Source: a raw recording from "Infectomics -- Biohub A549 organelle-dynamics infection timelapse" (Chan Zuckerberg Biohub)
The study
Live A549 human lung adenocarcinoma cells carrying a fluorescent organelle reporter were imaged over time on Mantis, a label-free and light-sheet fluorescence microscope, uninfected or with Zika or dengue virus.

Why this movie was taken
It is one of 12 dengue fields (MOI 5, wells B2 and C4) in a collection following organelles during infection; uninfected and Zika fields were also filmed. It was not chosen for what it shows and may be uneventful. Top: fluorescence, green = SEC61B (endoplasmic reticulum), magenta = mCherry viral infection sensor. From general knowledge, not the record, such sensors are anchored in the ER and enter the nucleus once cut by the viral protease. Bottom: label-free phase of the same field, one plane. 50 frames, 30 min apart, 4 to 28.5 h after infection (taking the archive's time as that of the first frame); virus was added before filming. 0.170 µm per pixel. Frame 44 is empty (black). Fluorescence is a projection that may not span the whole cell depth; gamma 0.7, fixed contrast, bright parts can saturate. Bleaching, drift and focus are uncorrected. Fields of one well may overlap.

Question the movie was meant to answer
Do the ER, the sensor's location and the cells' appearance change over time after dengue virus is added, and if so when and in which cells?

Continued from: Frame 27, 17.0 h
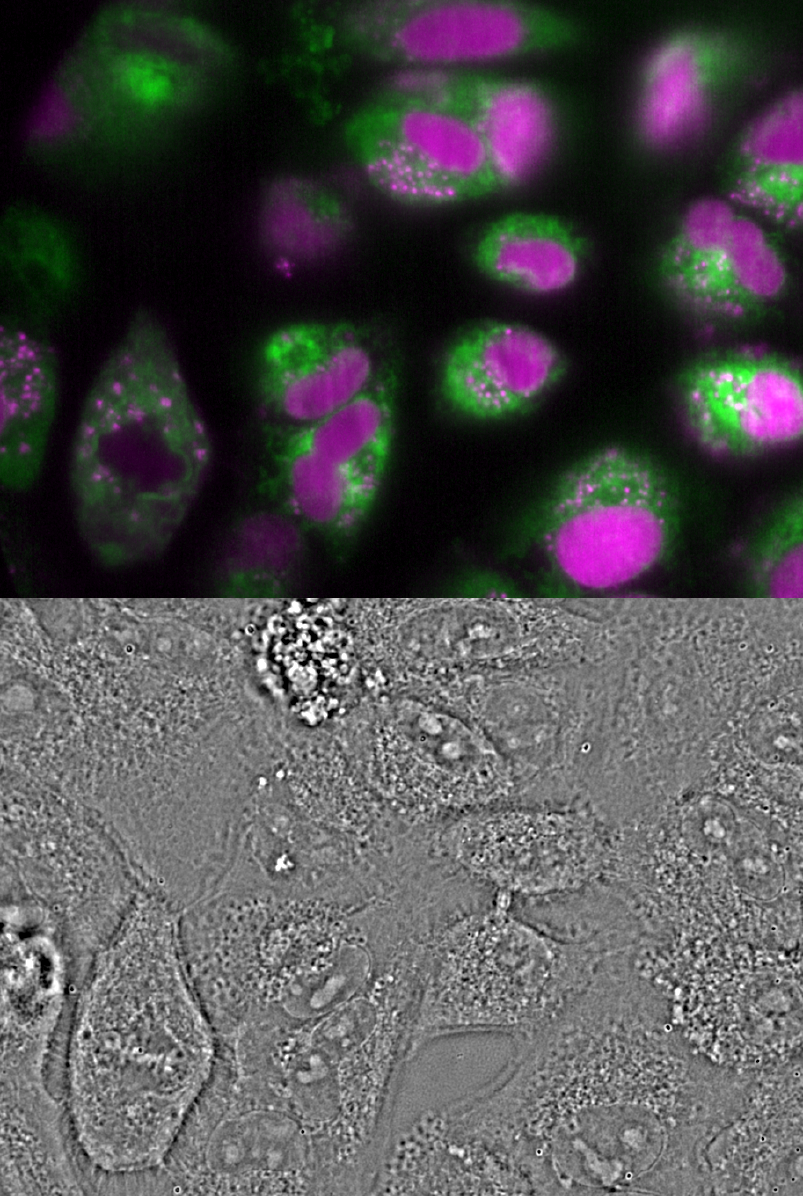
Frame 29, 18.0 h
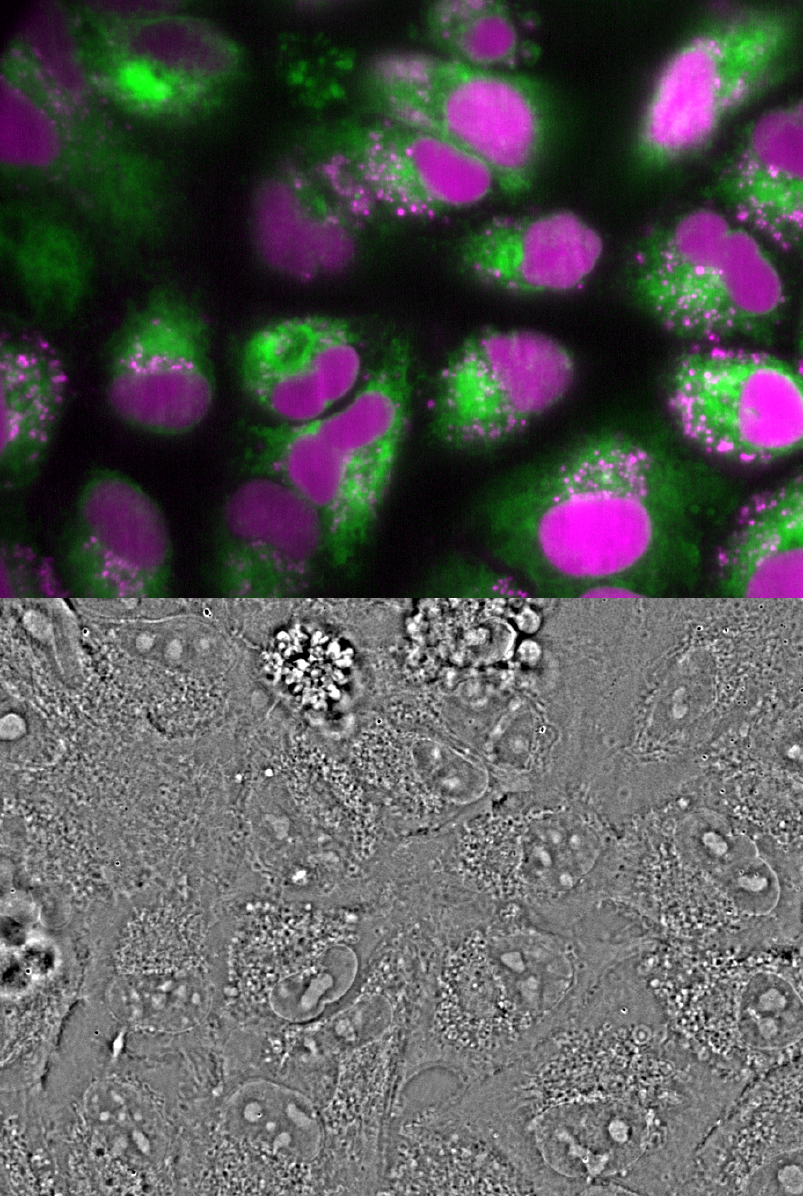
The large, once-dim neighbour has completed mitosis, confirming the 17 h reading. By 17.5 h two daughters have formed, with puncta and SEC61B-rich ER on the sides facing away from each other. That mirror arrangement fits lysosomes regathering around centrosomes left at the former spindle poles. Their nuclei are already mCherry-filled but remain dim, like their parent, so division redistributed the soluble pool without making it resemble strong sensor activation. A bright body between them in phase is probably the midbody.

The earlier gap-margin daughters spread; their nuclei enlarge and nucleoli return, while cells nearly close the remaining gap.

Beside the old apoptotic remains, an mCherry-positive cell still has a long, intact nucleus at 17.5 h, but by 18 h has collapsed into blebs around a small, rounded mCherry-filled nucleus. Retained nuclear signal suggests apoptosis rather than mitosis, though later frames must confirm it; infection remains a possible cause. Sharper focus makes increases in SEC61B patches unsafe to interpret.

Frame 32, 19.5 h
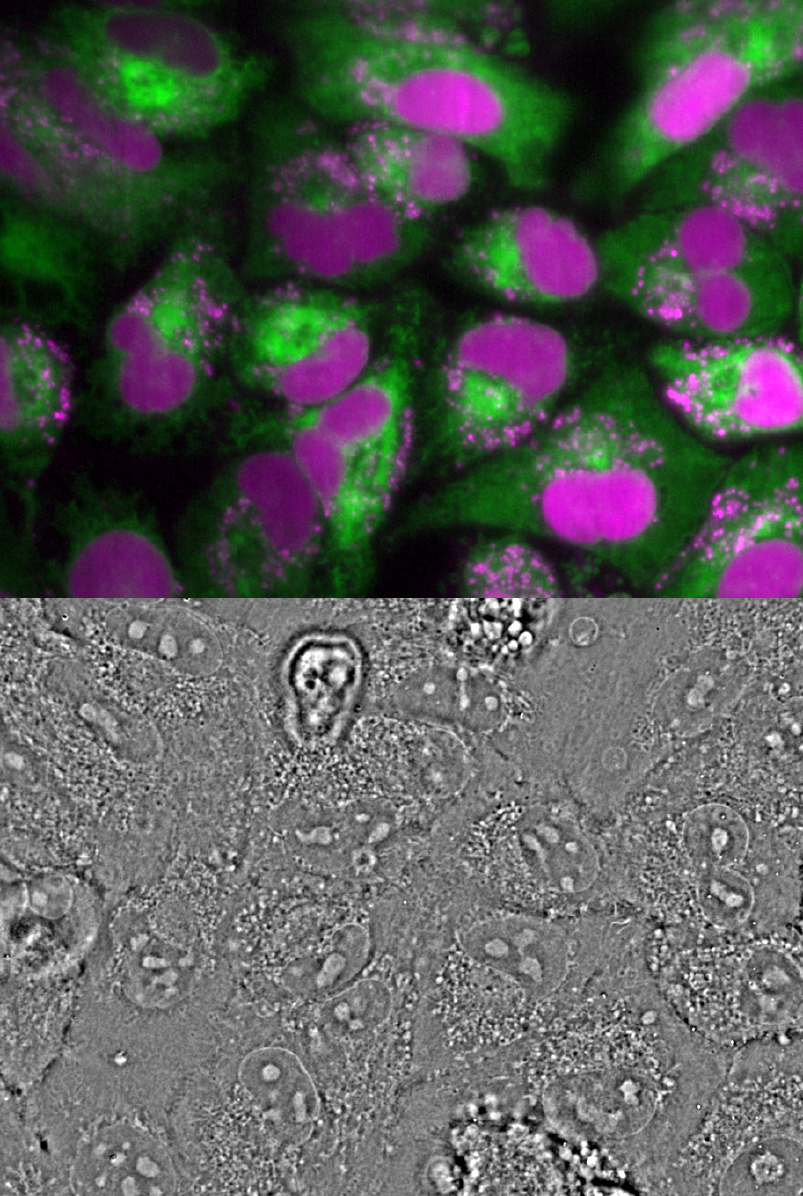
The sheet has become almost continuous, and several nuclei are bending further into lobes without losing their mCherry. In the cell beside the strongly labelled one at the edge, two overlapping lobes part by 18.5 h, keep a narrow link, and end as near-round bodies sharing one puncta cluster. mCherry stays inside them, so this is not mitotic envelope breakdown; microtubule pulling or cytoskeletal squeezing probably shapes the nucleus, although separate nuclei in one cell are possible. Lobed and paired nuclei were already present here at 4 h and also occur in uninfected fields, so the shape is no mark of infection by itself. The recent daughters keep curved nuclei around SEC61B-rich ER, probably a legacy of mitotic exit.

The cell that collapsed at 18 h fragments further without respreading or forming daughters, supporting apoptosis. The older remains swell into a smooth-edged body by 19 h, probably secondary necrosis. Another cell at the field margin becomes rounded and granular by 19.5 h, its fate unclear.

Peripheral SEC61B appears in many cells at once at 18.5 h, fitting a focus shift rather than ER expansion. Nuclear mCherry shows no clear new rise.

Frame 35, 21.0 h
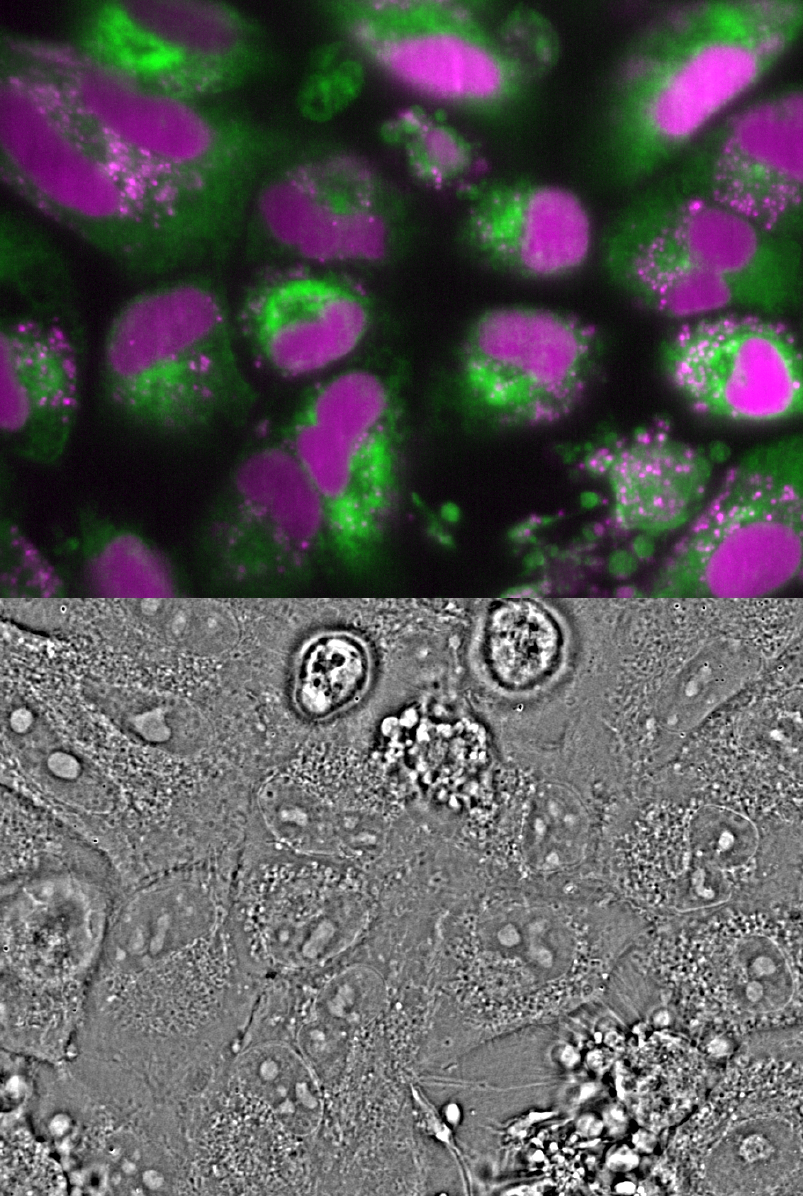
Death is now spreading through the sheet. A cell still flat at 19.5 h rounds and blebs by 20 h, then shrinks around a compact nucleus that keeps mCherry, fading only as it fragments by 21 h, which fits apoptosis. One of the brightest-nucleus cells, the one across the gap, stays spread until 20.5 h, then collapses within 30 min into a blebbed body, leaving thin strands behind. Puncta and SEC61B fill the body, but its filled nucleus is no longer seen. The soluble mCherry may have leaked out through failed membranes, or the condensed nucleus may lie above the imaged plane in a cell that has rounded up; later frames must also exclude division. The rounded marginal cell of 19.5 h also breaks up, settling its fate, and older remains swell smoothly, consistent with secondary necrosis.

Strong protease activity may precede death, but similarly bright cells survive and a dimmer one died, so sensor level alone does not decide which cell dies. The two uninfected fields show no comparable wave of collapse, which makes infection the likely background cause.

Several lobed nuclei broaden or smooth, so their lobing is at least partly reversible. The widespread loss of peripheral SEC61B probably reflects focus.

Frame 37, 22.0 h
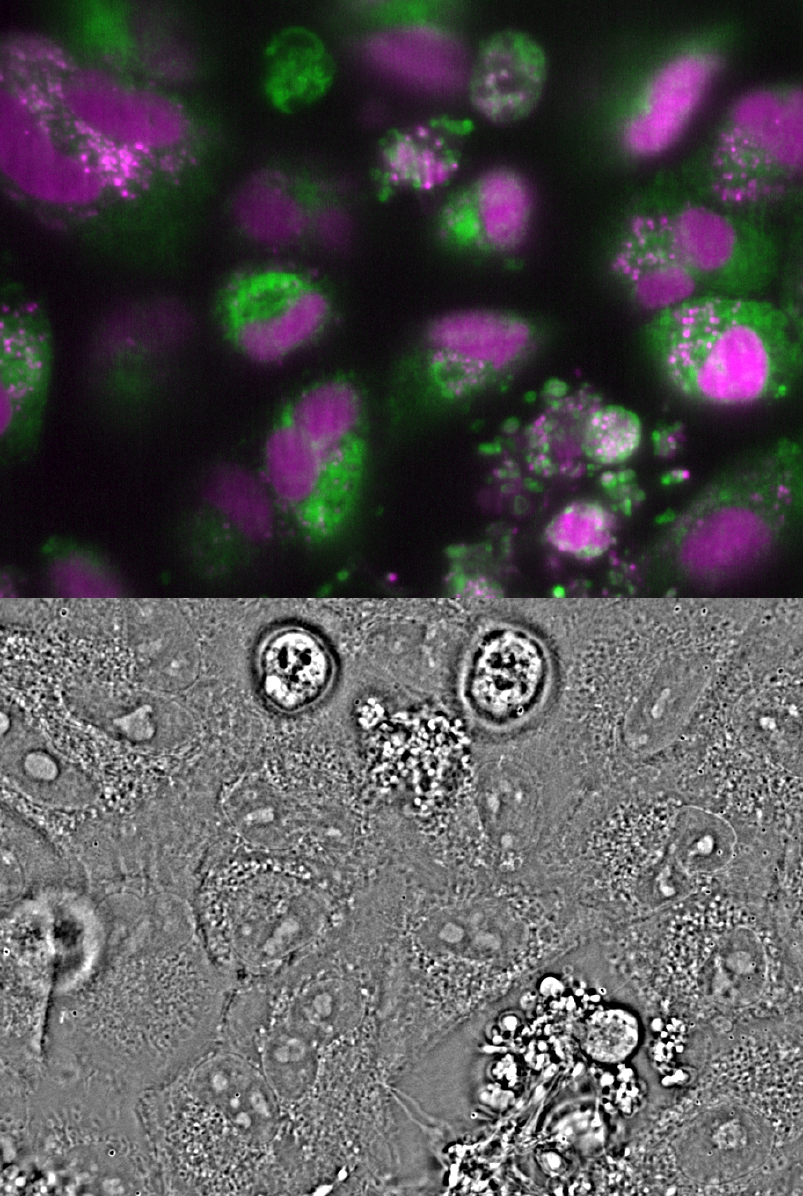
The two cells dying at 21 h now break apart without respreading, which favours apoptosis over division. The one that had the bright nucleus sheds many SEC61B-lined bodies by 21.5 h, and a blurred mCherry mass beside it suggests that nuclear mCherry survives out of the focal plane rather than having all leaked away. By 22 h two rounded bodies stand out among the fragments, one rich in SEC61B and puncta, the other strongly filled with mCherry. The second lies where the marginal cell's remains were, so it may be that cell's nucleus rather than a piece of this one.

The smaller dying cell shows two round mCherry-filled bodies at 21.5 h that are gone by 22 h, probably nuclear pieces or blebs that ruptured or left focus. The older swollen corpses keep their SEC61B, so ER membrane outlasts cell death.

Among survivors, the brightest-nucleus neighbour keeps its nuclear mCherry while its compact ER spreads outward, perhaps as it flattens toward the vacated space. Strong sensor signal therefore still does not predict immediate death. Fading elsewhere is probably focus, since phase shows those cells intact.

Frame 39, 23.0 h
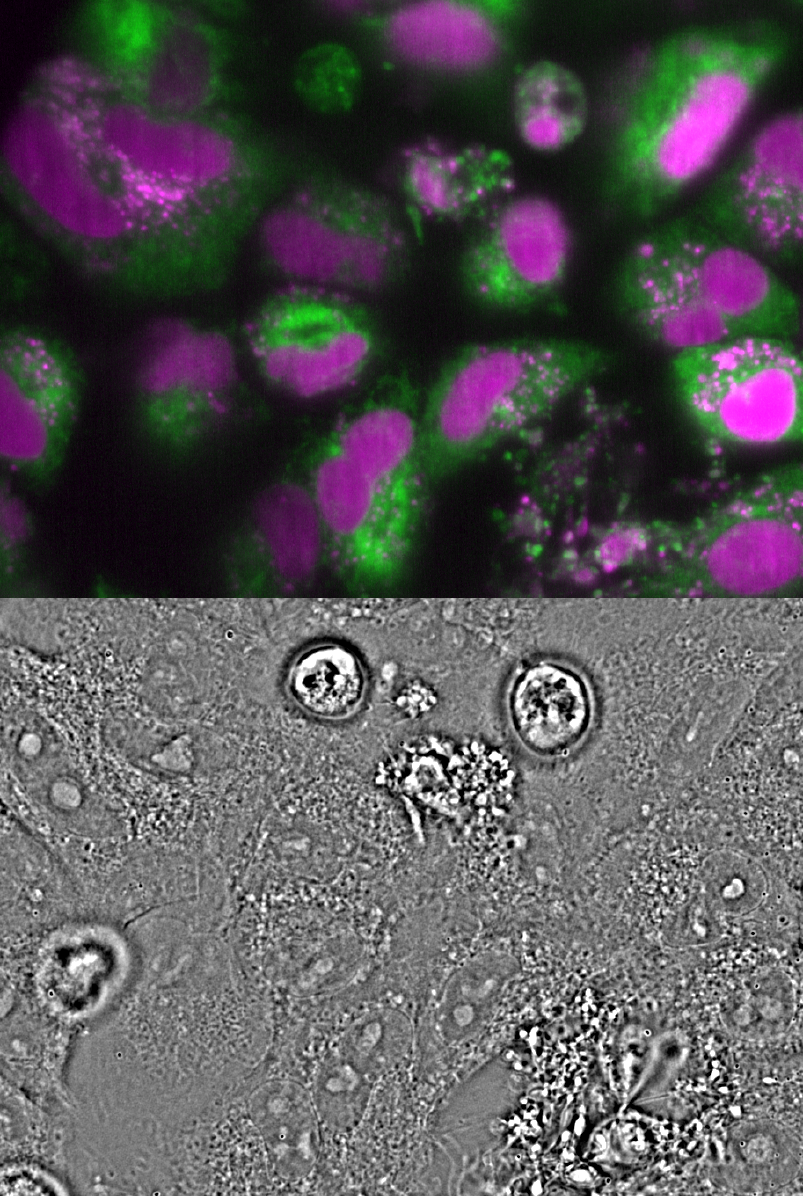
The dying cell beside the shrinking gap is moving from apoptotic fragmentation to loss of integrity. At 22.5 h its two large bodies are still filled, one with SEC61B and puncta and the other, possibly from the marginal cell, with mCherry, and another mCherry-rich pair comes into focus among the fragments. By 23 h phase shows mostly fine granular debris with one shrivelled and one rounded remnant. The SEC61B-rich body and the mCherry pair have gone, but the other body stays as a dimmer mCherry-filled remnant. Secondary rupture of some pieces is likely, although focus has also dropped toward the flat cells and others may have floated off. The smaller corpse shows a round mCherry body again at 22.5 h, so at least one of the pieces that vanished at 22 h had probably just left focus.

The surviving brightest-nucleus neighbour remains filled to the top of the display range, as it has been since about 18 h. Its apparent brightening at 22.5-23 h while most flat cells dim therefore cannot be read as fresh sensor cleavage; a thicker cell would also respond differently to focus. Its notched nucleus is intact. The simultaneous return of nuclei and peripheral SEC61B elsewhere is a focus effect.

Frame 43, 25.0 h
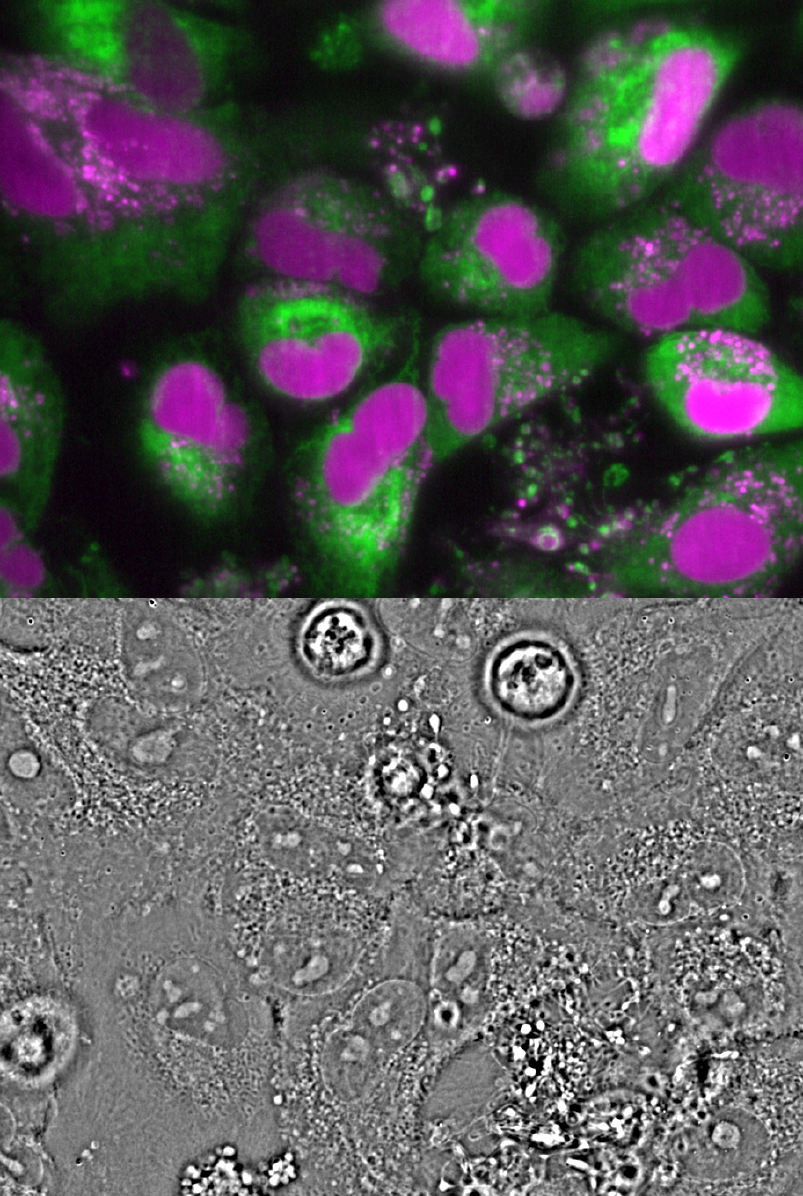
The sheet keeps losing cells, now including one whose nuclear mCherry had stayed dim. That cell, beside the lobed-nucleus cell, is still flat at 23.5 h, collapses into a blebbed body by 24 h and is granular clusters by 24.5 h. Its nuclear signal vanishes and only faint puncta and SEC61B remain, so apoptosis with early rupture is likely. Either strong sensor cleavage is not needed for death, or this cell reported poorly. The smaller corpse also comes apart: its round mCherry body, clear at 23.5 h, gives way by 24 h to scattered puncta and SEC61B fragments.

The brightest-nucleus cell survives with near-saturated mCherry. Its nucleus becomes cup-shaped around a tightening cluster of puncta, ringed by intense SEC61B. Lysosomes gathering at the microtubule-organising centre could indent it; viral ER remodelling is possible but unproven.

The wider ER and sharper nuclei appearing together across cells at 24 h reflect refocusing, so no new sensor activation can be claimed.

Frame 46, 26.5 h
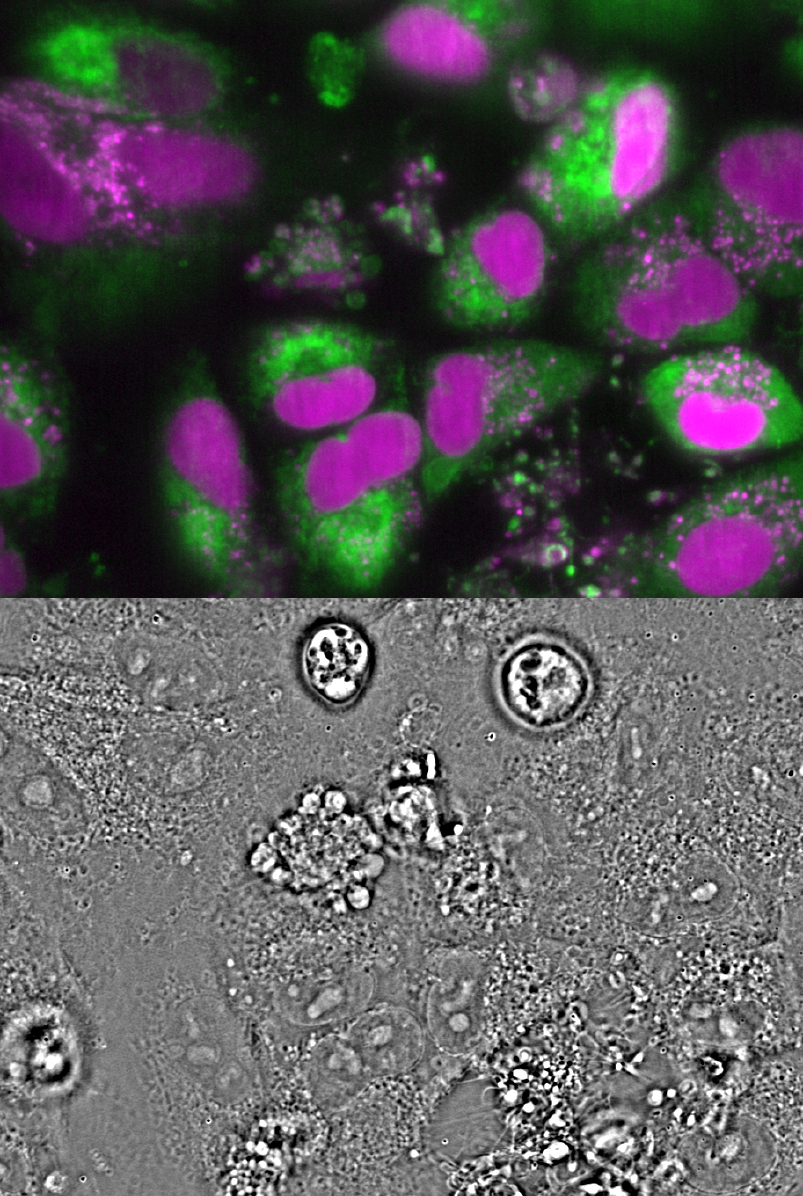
Another sheet cell collapses, and again it is one with only modest nuclear mCherry. Beside the shrivelled remains of an earlier death, this cell is still flat at 26 h, with SEC61B around an intact, faintly labelled lobed nucleus. By 26.5 h it has drawn into a knobbly mass of blebs. Most nuclear mCherry is gone, leaving a faint band beneath mixed SEC61B and puncta, without the diffuse fill seen in earlier mitoses. Apoptosis with nuclear failure or leakage is likely, though one frame cannot exclude division. Its position next to a corpse could be chance or could reflect a shared local stress or infection.

The cell with the near-saturated, cup-shaped nucleus stays spread, so strong nuclear mCherry still does not mark out the next cell to die. Two surviving neighbours' nuclei move close together as one rotates, probably by cytoskeletal pulling. Peripheral SEC61B narrows and then widens again, so no lasting ER remodelling is evident.

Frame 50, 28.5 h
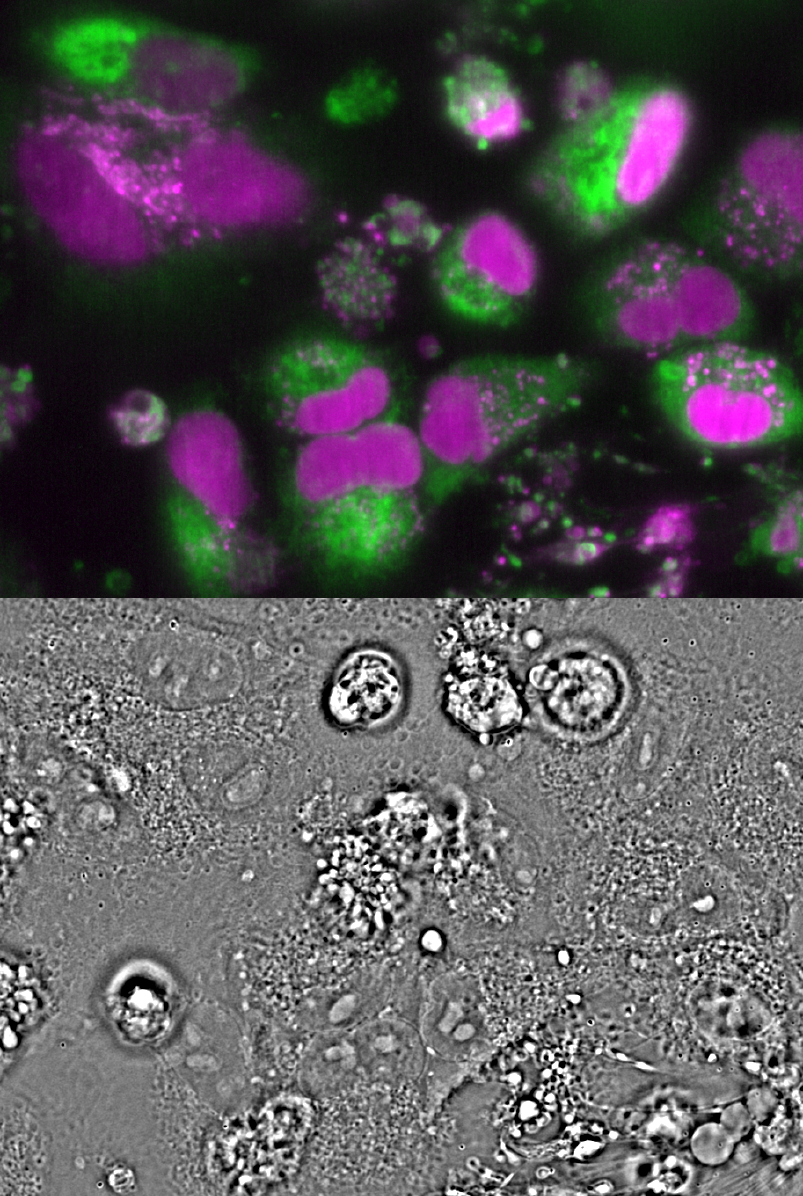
Three more sheet cells collapse, and the earlier one from 26.5 h tightens into a cluster of SEC61B and puncta without forming daughters, supporting apoptosis. One at the field margin breaks down by 27 h. Another, between two floating corpses and with a well-filled nucleus, contracts at 27.5 h and by 28 h is a small blebbed body that keeps mCherry in a shrunken nucleus, so it probably condensed before its nuclear barrier failed. The cell beside the old debris is intact at 28 h, but by 28.5 h only irregular mCherry and SEC61B masses remain among smooth, swollen blebs and fibres, probably retraction fibres; its fate is less settled.

The two brightest-nucleus cells survive, one with its nucleus still deeply indented by puncta. Across the movie, nuclear mCherry rises early in many cells and deaths accumulate from about 15 h, but signal strength does not predict which cells die. Uninfected cells filmed for the same time keep dark nuclei, go on dividing and show no such wave of death, so both changes are tied to infection, although no viral stain shows it cell by cell. SEC61B is somewhat more gathered beside nuclei than in uninfected fields, which fits viral ER remodelling, but the difference is modest and varies with focus.

